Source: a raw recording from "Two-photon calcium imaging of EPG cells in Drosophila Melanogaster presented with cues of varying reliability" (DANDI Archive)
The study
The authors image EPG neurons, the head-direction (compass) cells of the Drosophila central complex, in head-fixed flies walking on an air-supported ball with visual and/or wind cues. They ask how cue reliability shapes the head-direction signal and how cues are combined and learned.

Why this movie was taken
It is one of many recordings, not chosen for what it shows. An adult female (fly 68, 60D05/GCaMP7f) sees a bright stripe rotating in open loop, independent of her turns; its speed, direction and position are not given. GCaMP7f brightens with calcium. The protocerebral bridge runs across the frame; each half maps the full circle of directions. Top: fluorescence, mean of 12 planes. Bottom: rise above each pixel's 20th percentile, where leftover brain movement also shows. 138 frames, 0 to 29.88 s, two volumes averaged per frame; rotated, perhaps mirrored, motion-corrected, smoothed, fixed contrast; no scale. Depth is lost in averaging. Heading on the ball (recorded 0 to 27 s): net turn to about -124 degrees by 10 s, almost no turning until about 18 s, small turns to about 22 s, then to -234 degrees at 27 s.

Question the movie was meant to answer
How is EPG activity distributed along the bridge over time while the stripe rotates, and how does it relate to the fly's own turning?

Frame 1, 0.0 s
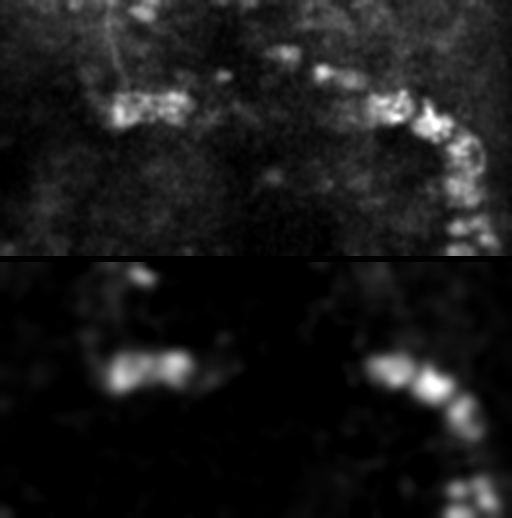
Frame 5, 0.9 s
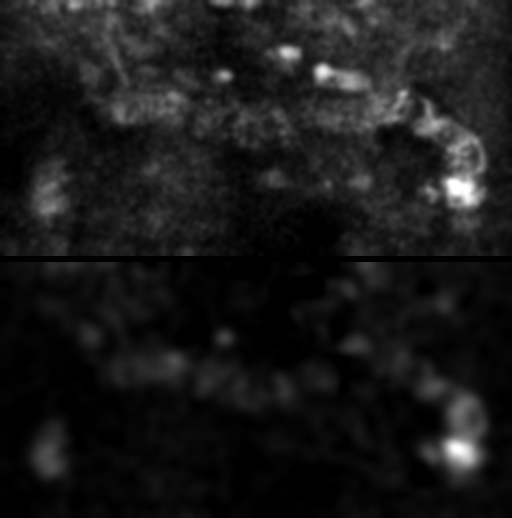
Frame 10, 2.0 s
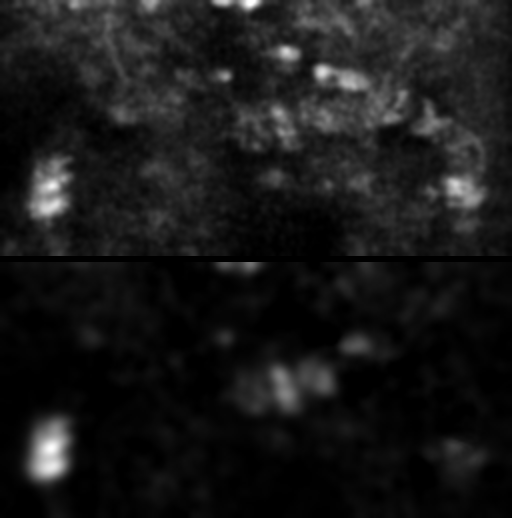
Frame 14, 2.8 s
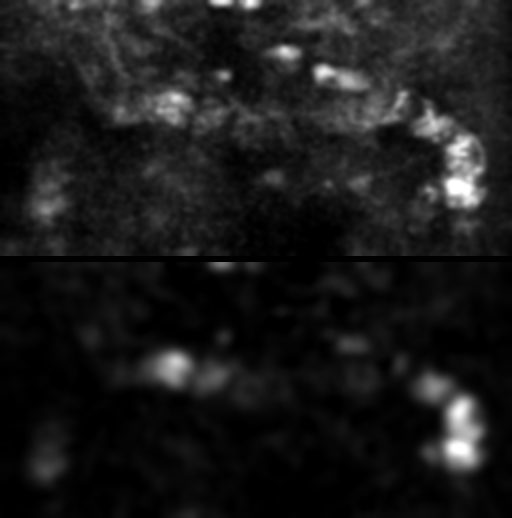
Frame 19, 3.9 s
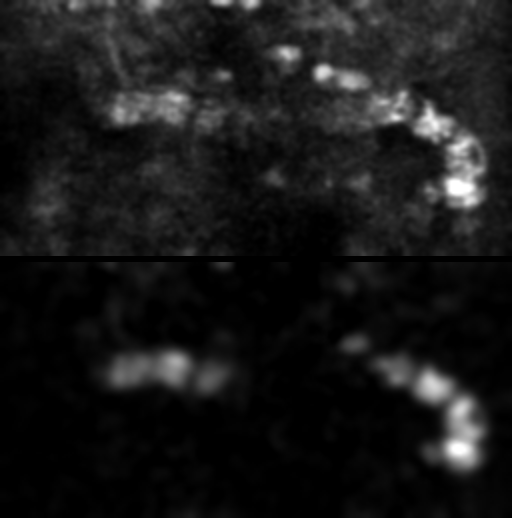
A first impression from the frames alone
Only one half of the compass cycle changes route: start-to-seam goes either way round, while seam-to-start usually passes through the same outer end. Seen: on resolved returns from the seam, calcium reappears in the same outermost glomerulus and then moves inward to the start heading (about 2.4-2.8, 14.4-15.0, 17.9-18.5, 21.5-22.5 and 25.5-26.4 s). The start-to-seam leg instead backs up over that outer end (0-2, 4-5, 19.5-21, 23-25 s) or continues through inner glomeruli (7.6-9.4, 11.6-13.1, 15.7-17.4 s). The return at 10-10.9 s is ambiguous. The sweeps therefore have the same direction as the returns, so a swing looks like a sweep that failed in one half-cycle. Inference: the bump probably follows the stripe over one half-turn, then loses it, perhaps where the stripe is poorly seen or mapped. With the target nearly opposite on the ring, both routes are similarly long and turn-related PEN drive could break the tie: the background and notes place about 41 and 36 degrees of turning in two early backward legs, and almost none during the sweeps at 11.6-17.4 s. The 19-21 s swing has only small turns and is the hard case.

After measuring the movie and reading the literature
Fly compass follows a stripe, sometimes swings back
In two flies watching a circling bright stripe, the compass signal crossed one half of its circle almost always in the same direction, but crossed the other half either onward or backward; the cause is untested, and the fly's own turning did not consistently predict which.

What could not be tested comes first. Stripe position is not in the file, PEN neurons were neither recorded nor silenced, and heading is given only each second. The cause of any route choice is therefore inferred.

What is seen is a repeating compass signal. It cycles every 3.87 s here, and every 1.94 and about 5.8 s in two other movies, close to listed stripe speeds. The decoder follows heading in a closed-loop wind movie (vector strength 0.85 against a limit of 0.56).

I scored each crossing in both bridge halves. In the main movie the return from the seam is outer in 6 of 7 legs, with one unresolved. The leg to the seam is outer in 4, inner in 2 and unresolved in 2 of 8. In a faster trial of the same fly the return is outer in 10, inner in 1 and unresolved in 4 of 15, against 4, 4 and 7 for the other leg. In fly 64 the leg to the seam is inner in 5 of 5, and its return is the variable one. Altogether the steadier leg runs onward in 21 of 22 clear cases, with 5 unresolved, while the other runs backward in 11, onward in 7 and is unresolved in 10.

Several results weaken this. The main movie alone is too small for significance. The 10.8 and 14.3 s returns change with scaling. Weak or inner legs cluster at 8-17 s, suggesting a slow state.

Averaging and calcium blur can make legs unresolved. They did not turn a steady rotation into the clear backward legs: 0-1 of 8 against 4 seen in the main movie, and 0 of 5 against 3 in fly 64. The faster trial lacks this control.

The proposed turning rule is poorly supported. Turning speed goes with route in the main movie (rho 0.68, 12 legs), but not in the other two (0.01 and -0.02). The swing centre moves near 17-18 s with the ball almost still, and in fly 64 stays put while the fly turns over 400 degrees.

The best account is stripe drive competing with a slow bias. It is incomplete: the backward component is stronger than a simple sum predicts, and the expected loss of bump strength on the variable leg is absent. Uneven stripe mapping or crossfading may contribute.

The nearest paper opened is the source, PMC12321575, which reports variable following of shifted cues. What is left as new is the leg count under continuous rotation, in two flies. Its Extended Data Fig. 7 could not be viewed.

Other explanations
1. Turn-related PEN drive chooses the route. For: in the main movie outer routing goes with turning speed (rho 0.68, p 0.02, 12 legs in about three autocorrelated blocks). Against: signed turning is not significant there (rho -0.45, p 0.14); turning speed gives rho 0.01 (27 legs) in the faster trial and -0.02 (9 legs) in fly 64. The bias angle flips near 17-18 s with heading at -123 to -124 deg, though its size is then near zero. In fly 64 it stays at 115-140 deg from about 5 to 22 s while heading goes from about -5 to -424 deg, though it is smaller than the stripe component. PEN activity was not recorded, and 1-s heading is coarse. Probability 0.12 as the main rule.

2. Standing against walking sets the route. For: the inner or weak legs at 8-17 s fall in near-immobility. Against: the 18.1 s return is outer while turning about 2 deg/s; the same fly near-still at 6-9 s of the faster trial is more outer than inner (0.50 against 0.22). Forward walking is not recorded. Probability 0.2 as a contributor.

3. Crossfade between two opposite places. For: both sectors brighten at 10.8 and 14.3 s, 14 of 55 legs are unresolved, and the backward component is strong. Against: 41 of 55 legs are clear in both halves. Probability 0.3 for some legs, and it may account for part of the backward component.

4. Stripe reversal. Against: steady rotation per block is described and timing keeps one clock. Not checked against a stripe record. Probability 0.05.

5. Imaging artefact. Averaging 12 planes, averaging two volumes, 2D projection, calcium blur and dim left and midline glomeruli could make legs unresolved or exaggerate dwell. Against: the uniform-rotation control does not make the clear backward legs. Not excluded for the faster trial. Probability 0.05 for the clear legs of the main and fly 64 movies, 0.25 for the faster trial.

6. Stripe partly unseen. The panorama is 360 deg but one upper-right panel was removed, and the holder may shade the eye. A possible cause of uneven drive; untestable here.

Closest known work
Nearest: PMC12321575 (opened in passages, source paper). Same: visual and other drives compete for the EPG bump and a displaced cue is followed variably. Different: discrete shifts and gain inversion. Left as new: counts of onward and backward legs under continuous rotation, with one leg less variable than the other in two flies.

PMC11365315 (opened in passages). Same: ring-attractor model that averages small conflicts and becomes winner-take-all for large ones. Different: a model; no swing/sweep alternation found.

PMC3866453 (opened in passages). Same: rodent head-direction model; conflict size decides how the packet moves, and 180 deg conflict pulls symmetrically. Different: rodent, static conflict.

PMC5440168 (opened in passages). Same: PEN neurons shift the EPG bump; cue jumps can reset it. Different: no open-loop stripe route in the passages.

PMC5328262 (search abstract only): model of landmark and motion integration with a remapped 270 deg arena.

From memory, not found in the searches and untested: Kim et al. 2017 on bumps that flow or jump.

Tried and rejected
- Plain phase unwrapping: steps reach 176-179 deg in the fly 68 movies, so routes were scored from sector activity at leg midpoints. dF/F and range-scaled scores disagree in strength or sign at 10.8, 12.1 and 14.3 s.
- Signed turning against route: not significant for pooled legs in any of the three movies. Turning speed: only the main movie.
- Bump-strength dip on the variable leg, predicted by a vector sum: not found.
- Static-plus-rotating simulation: failed to give the backward component.
- Fly 65: strongest frequency 0.08 and 0.10 Hz, at or near the search edge, and no readable travelling bump. Counts neither way.
- My earlier reading that both legs simply vary in the faster trial: corrected, because dF/F counts show returns 10 outer to 1 inner.
- Wind control: closed loop and another fly, so it validates the decoder but cannot separate wind from self-motion.

